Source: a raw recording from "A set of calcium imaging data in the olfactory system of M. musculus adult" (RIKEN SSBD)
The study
Two-photon GCaMP imaging in living adult mice of sensory neurons, their axon terminals in olfactory bulb glomeruli, and mitral/tufted cells, comparing activity during nasal airflow and during odors at several dilutions.

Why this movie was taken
It is one trial of a concentration series that also includes butyric acid dilutions and a blank. The mouse is tracheotomized, with artificial sniffing at one cycle per 0.6 s (inferred). The indicator is GCaMP3 in mitral/tufted cells (dendrites in glomeruli, inferred). The odor, from the label 'Hex100', is 'Hex' (hexanoic acid or hexanal) at 1:100. Both panels show the same 509 x 24 µm strip, 0.66 µm per pixel. Top: fluorescence, fixed contrast, lightly smoothed. Bottom: dF/F against the mean of 48-53 s, 4 µm blur: black no change, red +30%, yellow +80%, white +150% or more, blue -25%, cyan -50%. 207 frames, 0.106 s apart, each the mean of 3 scans, cover 48.0 to 69.8 s of a 73 s recording. Stimulus times are not recorded; onset near 55 s is inferred from sampled trials of the series. No sniff trace, motion or bleaching correction; detector offset not subtracted.

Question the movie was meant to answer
Does fluorescence along the strip change around the inferred odor time, and if so where, in which direction and for how long?

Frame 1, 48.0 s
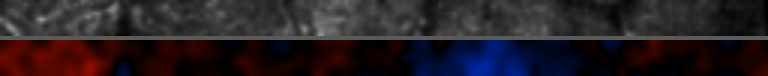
Mitral and tufted cells, the output neurons of the olfactory bulb, each send an apical dendrite into a glomerulus, where its tuft receives glutamate from sensory axons that share one odorant receptor. Spikes and synaptic input there raise dendritic calcium, which GCaMP3 reports, while periglomerular and short-axon cells restrain these tufts and their neighbours, so an odor can excite some glomeruli and suppress others. Mouse glomeruli are typically 50-100 µm wide, so this 509 µm strip probably crosses several; its fine, tangled processes fit dendritic neuropil, and the dark gaps are probably vessels or glomerular borders. Airflow alone can drive sensory neurons mechanically, so artificial sniffing may pace the tufts even without odor. The trial asks what strong 'Hex' adds to that background.

The inferred odor onset is still about 7 s away, and the dendrites are not at a uniform rest. Tufts in a stretch about 70 µm wide at one end sit modestly above their own baseline mean, while a group just past the middle sits below its mean, by somewhat less than a quarter. Neighbouring glomeruli probably fluctuate independently or at different sniff phases, although one frame cannot separate this from slow drift or tissue motion.

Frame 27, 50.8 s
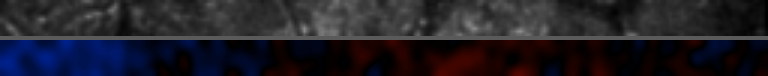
The tufts fluctuate around baseline before the inferred odor onset in a regular rhythm, and no group holds a sustained rise or fall. Calcium in the end tufts dips 5-10% below its mean at 48.3, 49.0, 49.6, 50.1 and 50.7 s and returns to or above baseline between dips, about one cycle per 0.6 s, which matches the artificial sniff. The group just past the middle cycles in the opposite direction by about 3-5%: it is lowest when the end tufts peak and slightly high when they dip, as now. This repeating cycle makes the slow drift considered earlier an unlikely main cause.

The roughly 85 µm of neuropil before the dark gap swings as a block by about 4%, roughly with the end tufts. Tufts within one glomerulus sharing airflow-driven sensory input would behave this way, and different glomeruli could be driven at different sniff phases. The tissue slides sideways by only about 0.1 µm or less, so lateral movement is a poor explanation, but focal movement cannot be excluded without a sniff trace. An odor response will have to be larger or last longer than this background.

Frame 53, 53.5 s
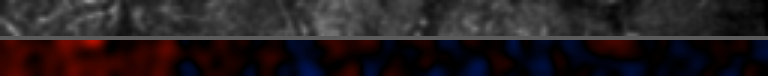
Mitral and tufted dendrites keep cycling around baseline, and no odor response has begun, consistent with an inferred onset still more than 1 s away. The end tufts rise by 5-12% and fall by 3-8% once per sniff-length cycle: they peak at 51.0, 51.6, 52.2, 52.8 and 53.4 s and dip at 51.3, 51.9, 52.5 and 53.1 s. Five peaks 0.6 s apart fit airflow releasing a little sensory glutamate at each artificial sniff.

The group beyond the dark gap just past the middle runs opposite: it is slightly up when the end tufts are lowest and near or below baseline when they rise. Glomeruli driven at different sniff phases could do this, and so could tissue tilting through the focal plane. The latest rise spreads past the end group's dark border, where the neighbouring stretch cycles in step but more weakly, and is strongest in a small patch at the strip's edge, so part of it may be light or movement rather than shared glomerular input.

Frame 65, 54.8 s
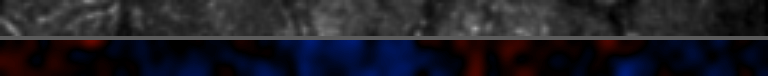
Tufts across the strip keep cycling and no sustained odor response has begun, as expected just before the inferred onset. The end group dips at 53.7 s and again at 54.3 s, following the dip at 53.1 s. This 0.6 s spacing strengthens the case for locking to the artificial sniff, although a faster heartbeat rhythm sampled this coarsely could mimic it. The group beyond the dark gap is above baseline at both new dips and below it at 53.9 and 54.6 s, so the near-opposite phase persists.

The swings are small, about 6-7% either side of the mean in the end tufts, and the fine processes keep their place and detail while they dim. A blank trial of this series shows the same rhythm, so airflow without odor is enough to produce it. Mouse sensory neurons can sense airflow mechanically, which makes weak glutamate release at each sniff a likely source; a small focal movement driven by the airflow remains possible.

The roughly 85 µm of neuropil before the gap is now modestly below baseline, but it also dipped at 54.1 s and recovered, so this is not yet odor suppression.

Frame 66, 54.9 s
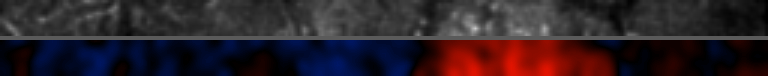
Tufts beyond the dark gap have probably begun responding to the odor. Within one 0.1 s frame they jump from near baseline to about 15-25% above it across an 80 µm core, with about 10% in the 35 µm flank beyond, more than any earlier swing here and at about the inferred onset. The rise is bounded by this gap and the next dark zone, and has more than one peak, so it could span one large glomerulus or two adjacent ones. The bright structures gain intensity in place, which favours calcium entry from strong sensory input over tissue movement.

The jump falls about 0.6 s after the end group's 54.3 s dip, when this group usually rises and the end tufts dip, as they modestly do again now. Odor drawn in by a sniff would fit that timing.

Tufts before the gap stay modestly below baseline without deepening, so lateral inhibition is not shown. One frame cannot yet show that the rise is sustained.

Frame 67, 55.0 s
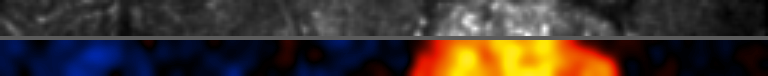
The odor is now strongly driving the tufts beyond the dark gap: the rise seen one frame ago has steepened to about 80% above baseline, adding roughly 50% in 0.1 s. Glutamate from sensory axons probably depolarizes many sister mitral/tufted cells together, so calcium enters through synaptic and voltage-gated channels as they fire. Individual processes brighten without shifting, and no earlier swing came close to this size, so tissue movement is now an unlikely main cause.

The strongest calcium rise fills about 80 µm, roughly one glomerulus, while the 35 µm flank farther from the gap responds less. That flank could be the same glomerulus's edge or a weaker neighbour. The weaker rise spreading into the dark gap is probably partly blur and out-of-focus light.

Tufts just before the gap return to near baseline as their neighbours rise, so their earlier dip was probably background cycling rather than lateral inhibition. The far end tufts stay modestly low.

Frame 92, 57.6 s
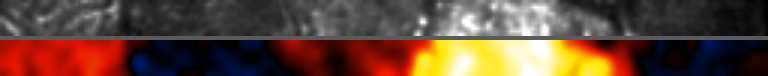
The tufts beyond the dark gap now hold a sustained odor response that pulses with each sniff. Averaged over the core, calcium reaches about 130% above baseline by 55.8 s, with the brightest structures at or above 150%. It then rises and falls every 0.6 s, with peaks at 55.2, 55.8, 56.4, 57.0 and 57.6 s and troughs near 100%. Renewed glutamate release at each inhalation, outlasting calcium clearance between sniffs, would explain this rippled plateau. The flank peaks near 77% and passes half of that within about 0.02 s of the core, so it is weaker rather than slower. Bright puncta in the gap also intensify and probably include active processes.

The end tufts climb in steps of one sniff, from a peak of 4% at 55.8 s to 27% at 57.6 s with dips between. A blank trial shows similar rises to over 20%, so this need not be an odor response. The neuropil before the gap rises about 10-19% with its own sniff pulses.

The dim neuropil beyond the flank stays at its mean level but loses its sniff rhythm, which swung about 1.5% either side before odor. The blank keeps it, so odor probably suppresses airflow-paced activity there, perhaps through lateral inhibition.

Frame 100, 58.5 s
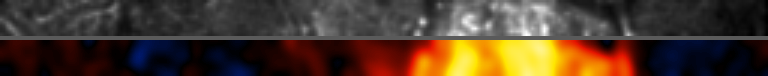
The responding tufts beyond the dark gap stay strongly active, and the sniff ripple rides on a slowly sinking plateau. The core's farther half peaks at about 130% above baseline at 58.2 s, 0.6 s after a peak of 136%, then falls to about 96% by 58.5 s; the flank drops from about 64% to 45%. Pulsed glutamate release lets calcium partly decay between sniffs. Both this peak and this trough are lower than those before, which could reflect adaptation or feedback inhibition.

The end tufts do not hold their rise. They fall from 27% to 6% by 57.9 s, recover to about 19% at 58.2-58.3 s, then return almost to baseline. Their peaks now coincide with the core's, unlike the near-opposite phase before odor. Most of this change belongs to the core: relative to other groups, odor input drives it at a different point in the sniff than airflow alone did. The end processes keep their detail at 57.9 s, so a focal shift is not needed to explain that dip, though they soften somewhat at 58.5 s.

The stretch beside the end tufts stays 1-3% below baseline, which a blank trial also shows, so its level does not establish suppression.

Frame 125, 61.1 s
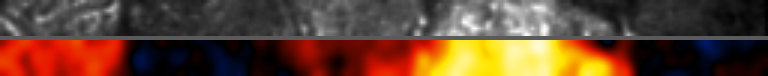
The odor-responsive tufts beyond the dark gap keep up a strong calcium plateau about 6 s after the inferred onset, but it weakens gradually. Each sniff still brings one pulse, with lows at 58.5, 59.0, 59.6, 60.3 and 60.9 s. The peaks in the core's farther half slip from 131% above baseline at 58.8 s to 115% at 61.1 s, about a fifth below the first peaks, and the flank follows. The same tissue shows no such decline in a blank trial, so bleaching is unlikely; adaptation of the sensory neurons or feedback inhibition would fit. In other work, glomeruli habituate to 30 s of odor through reduced sensory input (PMC4585128).

The end tufts also pulse once per sniff, in step with the core. Their peaks stay near 15% until 60.1 s, then reach 23% at 60.6 s and just over 30% now, while each trough returns to within a few percent of baseline. Growth over two cycles suggests changing drive or inhibition. However, a blank trial also raises these tufts to over 20% at its peaks, so odor is not required.

The stretch beside them stays 1-2% below baseline, with its sniff rhythm cut to about half. The neuropil beyond the flank still has no measurable rhythm, so odor seems to quiet airflow-paced input outside the responding glomerulus.

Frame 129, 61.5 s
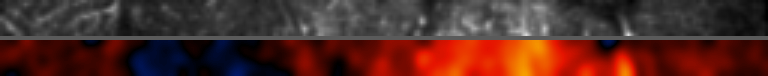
The tufts beyond the dark gap lose much of their calcium, perhaps as odor drive begins to end about 6.5 s after the inferred onset. Averaged over the core, calcium falls from about 98% to 40% above baseline in 0.4 s, well below the earlier troughs near 75-80%, and the flank falls with it. The core's processes dim largely in place, at a rate plausible for GCaMP3 decaying with little fresh glutamate input. A low is also due about now, one sniff after that at 60.9 s, so only a missing rebound would show odor offset or adaptation.

The end tufts hold just above 30% until 61.2 s, then drop to about 8%. The process at the flank's outer border brightens as the core dims, as it has at each sniff trough during the odor, so this is not a new event.

The dim neuropil beyond the flank is new: from about 2% below baseline at 61.3 s it rises to 11% above within 0.2 s, after showing no sniff rhythm for 6 s. The other odor trials of the series show a similar jump near this time and the blank does not. Release of these cells from odor-driven suppression would explain it, although a focal shift at odor offset could add to it.

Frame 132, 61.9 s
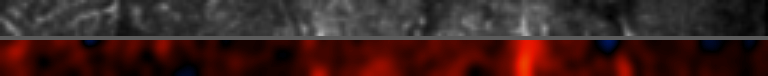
The odor response is probably ending: the tufts beyond the dark gap keep losing calcium through the window when the sniff rhythm predicted a rebound. The core average falls from about 40% to 14% above baseline within 0.4 s, and the farther flank also nears baseline. The core's structures dim in place, fitting calcium clearance after sensory glutamate release stops. Adaptation or feedback inhibition remains possible.

One narrow process in the core still holds about 30-40%, so individual dendrites probably clear calcium at different rates or carry residual activity.

The end tufts and the neuropil before the gap rise to about 13-17% around 61.7-61.8 s, then fall back, so their sniff-paced pulses continue while the core's is missing. The stretch beside the end tufts climbs from 2% below baseline to about 5% above. The dim neuropil beyond the flank peaks at 12% at 61.7 s, then falls to 4%. Rebound of two groups whose rhythm was damped during odor is compatible with release from inhibition, though a focal shift at odor offset could contribute.

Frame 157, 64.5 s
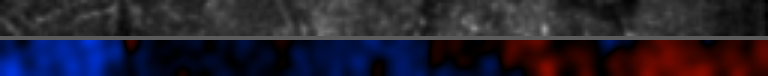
The odor response has largely subsided, leaving weak activity that pulses with every sniff in the tufts beyond the dark gap. After reaching 13% above baseline at 62.1 s, the core's farther half rebounds to 38% at 62.4 s, then peaks again at 62.9, 63.6 and 64.2 s with heights falling from 34% to 27%; it drops to 6% by 64.5 s. These pulses keep the timing seen during odor, in step with the end tufts, not the opposite timing before odor. That favours residual odor over a return to airflow drive alone, though it is not proof. The narrow process that stayed active at 61.9 s fades, and a spot about 14 µm away becomes the core's strongest signal, so sister dendrites may differ in activity or move through focus.

The end tufts sink in steps, with dips from 6% to 14% below baseline and partial recovery each sniff, most fully at 64.1 s. The neuropil before the gap also drifts below baseline. Post-odor inhibition is possible, but the end processes soften at some lows, so a focal shift may contribute.

The dim neuropil beyond the flank now swings strongly with each sniff, from about 1-3% to 10% above baseline. Its rhythm is back and about twice its pre-odor size, as expected if odor had suppressed it.

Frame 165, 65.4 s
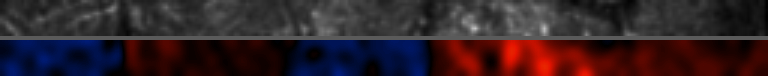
The tufts beyond the dark gap still follow a weak rhythm matching the sniff cycle, about 10 s after the inferred odor onset. Their core's farther half rises to about 23% above baseline at 64.7-64.8 s, falls to about 5% by 65.1 s and returns to 22% by 65.4 s, with about 30% at the strongest sites. This 0.6 s spacing suggests that each sniff still releases some glutamate, driven by residual odor or airflow. The strongest peaks recur at two narrow sites about 20 µm apart.

The end tufts follow the same rhythm from a lower level: about 9% below baseline at 64.8 s, 16% below at 65.1 s and 6% below at 65.4 s. The neuropil before the gap swings between 5% and 9% below. Neither group sinks in a blank trial, so bleaching from scanning alone is unlikely, and post-odor inhibition could explain the lowering. The end processes are somewhat softer than before odor, so a slow focal shift could too.

The neuropil beyond the flank swings oppositely, between 2% and about 8% above baseline, as different glomeruli did before odor.

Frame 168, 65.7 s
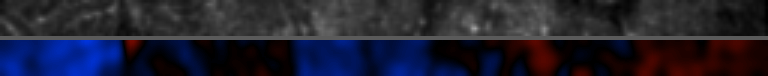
The tufts beyond the dark gap fall through another trough of their weak rhythm, and no sustained odor response is left between the pulses. Their core's farther half falls from about 19% above baseline at 65.5 s to 4% by 65.7 s, while the nearer half dips just below baseline; what remains lies mainly at the recurring site farther from the gap. This low comes 0.6 s after that at 65.1 s and is about as deep, so it does not show that residual odor drive is fading. Bright puncta dim in place, fitting calcium clearance between pulses of glutamate.

The fall is not confined to this glomerulus. The end tufts drop to about 14% below baseline, and the neuropil before the gap sits about 8% below. Shared pacing by the sniff explains the common timing, since the neuropil beyond the flank, which runs at the opposite phase, dips to 1% above baseline at 65.6 s and then rises while the tufts keep falling. A small focal shift could add to the drop, although the end processes remain traceable.

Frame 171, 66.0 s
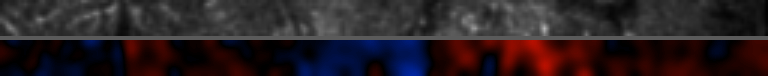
The tufts beyond the dark gap produce another weak pulse, so the residual drive has not ended. Their core's farther half rises from about 4-6% to 15% above baseline, mostly between 65.8 and 65.9 s, and holds near there at 66.0 s, with about 20% at the strongest sites. This pulse comes 0.6 s after the one at 65.4 s and is smaller, about 15% against 22%, with the strongest signal recurring at the same site. Each sniff probably still releases sensory glutamate, with or without leftover odor.

The end tufts recover in the same 0.3 s, from about 14% below baseline to 1% below. Their peaks have climbed over the last three cycles, which argues against steady post-odor inhibition, though inhibition could be wearing off.

The neuropil before the gap joins weakly, rising from 8% to about 4% below baseline. Because its mean stays low through the cycle, local inhibition could be holding it down, but a slow focal shift could too.

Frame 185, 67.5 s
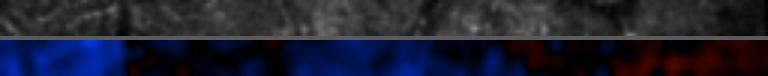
The tufts beyond the dark gap continue their weak, sniff-like rhythm, with troughs that now reach baseline. Their core's farther half falls from about 15% to 1% above baseline by 66.3 s, rebounds to 21% at 66.5 s (about 30% at the strongest sites), then drops to about 4% by 66.9 s. A smaller rise to 13% at 67.2 s gives way to baseline at 67.5 s, with the part next to the gap slightly below it. Lows 0.6 s apart fit glutamate release paced by the sniff. Peaks of 15%, 21% and 13% vary too much for one weak cycle to show that the drive is fading.

The end tufts keep cycling, and they recover to about 2% below baseline at both 66.6 and 67.2 s between lows of 10-12% below. Their peaks hold near baseline, so any inhibition is not constant through the cycle. The neuropil beyond the flank tends to peak when they are low, the opposite phase.

The neuropil before the gap stays 3-10% below baseline with a reduced rhythm. A blank trial does not show this lowering, which makes bleaching less likely; lasting inhibition or slow focal drift remain compatible.

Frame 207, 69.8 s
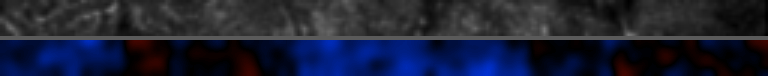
The tufts beyond the dark gap lose their weak residual drive over the last cycles. Pulses in the core's farther half fall from 12% above baseline at 67.7 s to 8% at 68.3 s and about 0-1% at 69.0 and 69.6 s, while the half nearer the gap sinks up to 10% below. By 69.8 s most of the core lies below baseline, joining the neuropil before the gap. A blank trial ends with this core about 4% below baseline too, so its mild undershoot need not follow from odor. The neuropil before the gap is different: it lies 6-11% below here and near baseline in the blank, which fits post-odor inhibition or reduced tonic firing, or a focal shift in this trial.

The end tufts swing from about 14% below baseline at 68.6 s to 3% above at 69.0 s and again at 69.6 s, so steady post-odor inhibition is unlikely there. Their processes sharpen slightly as they recover, keeping motion a possible contributor.

Overall, only the tufts beyond the gap show a large, sustained rise, lasting about 7 s. Suppression shows best as a loss of sniff rhythm during odor in the neuropil beyond the flank, not as a fall in level.

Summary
Mitral and tufted cells collect receptor-specific sensory input in glomerular dendritic tufts, where GCaMP3 reports calcium from synaptic input and firing. Before odor (48.0-54.8 s), most groups swung by a few percent every 0.6 s, matching the sniff. The end group and the group beyond the dark gap ran opposite. A blank trial shows the same rhythm, so airflow probably paces it without odor.

At 54.9 s, tufts beyond the gap rose 15-25% above baseline; the core averaged 66% at 55.0 s and about 130% by 55.8 s, with the brightest structures at 150% or more. This roughly 80 µm core is probably one glomerulus; a 35 µm flank rose at the same time but about half as far. Both pulsed every 0.6 s, fitting glutamate release renewed by each inhalation, and the peaks slipped by about a fifth by 61.1 s, probably through adaptation or inhibition. Core calcium fell to about 14% by 61.9 s, probably as odor drive ended. Weak pulses of 38% falling to about 20% recurred until 66.5 s, then faded; the end level of the core, a few percent below baseline, resembles the blank. The neuropil beyond the flank lost its rhythm during odor, then jumped to about 12% above baseline at 61.5-61.7 s and resumed cycling.

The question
The movie answers this well for the main increase and partly for decreases. Fluorescence rises strongly beyond the dark gap just past the middle, across about 130 µm including the flank. The change is local and positive, starts at 54.9 s, near the inferred onset, and lasts about 7 s, with weaker pulses for about 5 s more. The blank has no such rise, which supports the link to odor, although stimulus times are not recorded. The end tufts average about 10% above baseline during odor, but they average 8% in the blank, so their rise is not shown to be odor-driven. The neuropil before the gap rises about 13% during odor, against about 3% in the blank, and sits about 5-8% below baseline afterward. No stretch falls clearly in level during odor. Suppression appears as lost rhythm beyond the flank, from swings of about 1.5% either side to none measurable. The stretch beside the end tufts loses about half its rhythm.

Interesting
First, odor abolishes the sniff rhythm beyond the flank although that neuropil does not respond with a rise. The three butyric acid trials examined show the same loss and a jump near odor offset; the blank keeps its rhythm. Movement driven by the sniff should have continued, so much of this rhythm is probably neural, and lateral inhibition from active glomeruli is a candidate. I am fairly confident of the loss, less of the cause. Local GABA-receptor block with a sniff trace would test it.

Second, the core runs opposite to the end tufts before odor but in step with them during odor and in the weak pulses afterward (65.4 and 66.0 s, for example). In the blank they stay mostly opposite. Odor probably shifts the core's sniff phase, and the lasting shift favours residual odor over airflow alone for the late pulses. My confidence is moderate; repeated trials and a photoionization detector at the nose would help.

Third, the neuropil before the gap and the troughs of the end tufts end below baseline, unlike in the blank. Two other trials that drove the core also left the neuropil before the gap about 5% low. This could be post-odor inhibition or reduced tonic firing, but a focal shift is not excluded and my confidence is low. Focus-corrected repeats with a calcium-independent reference would separate them.

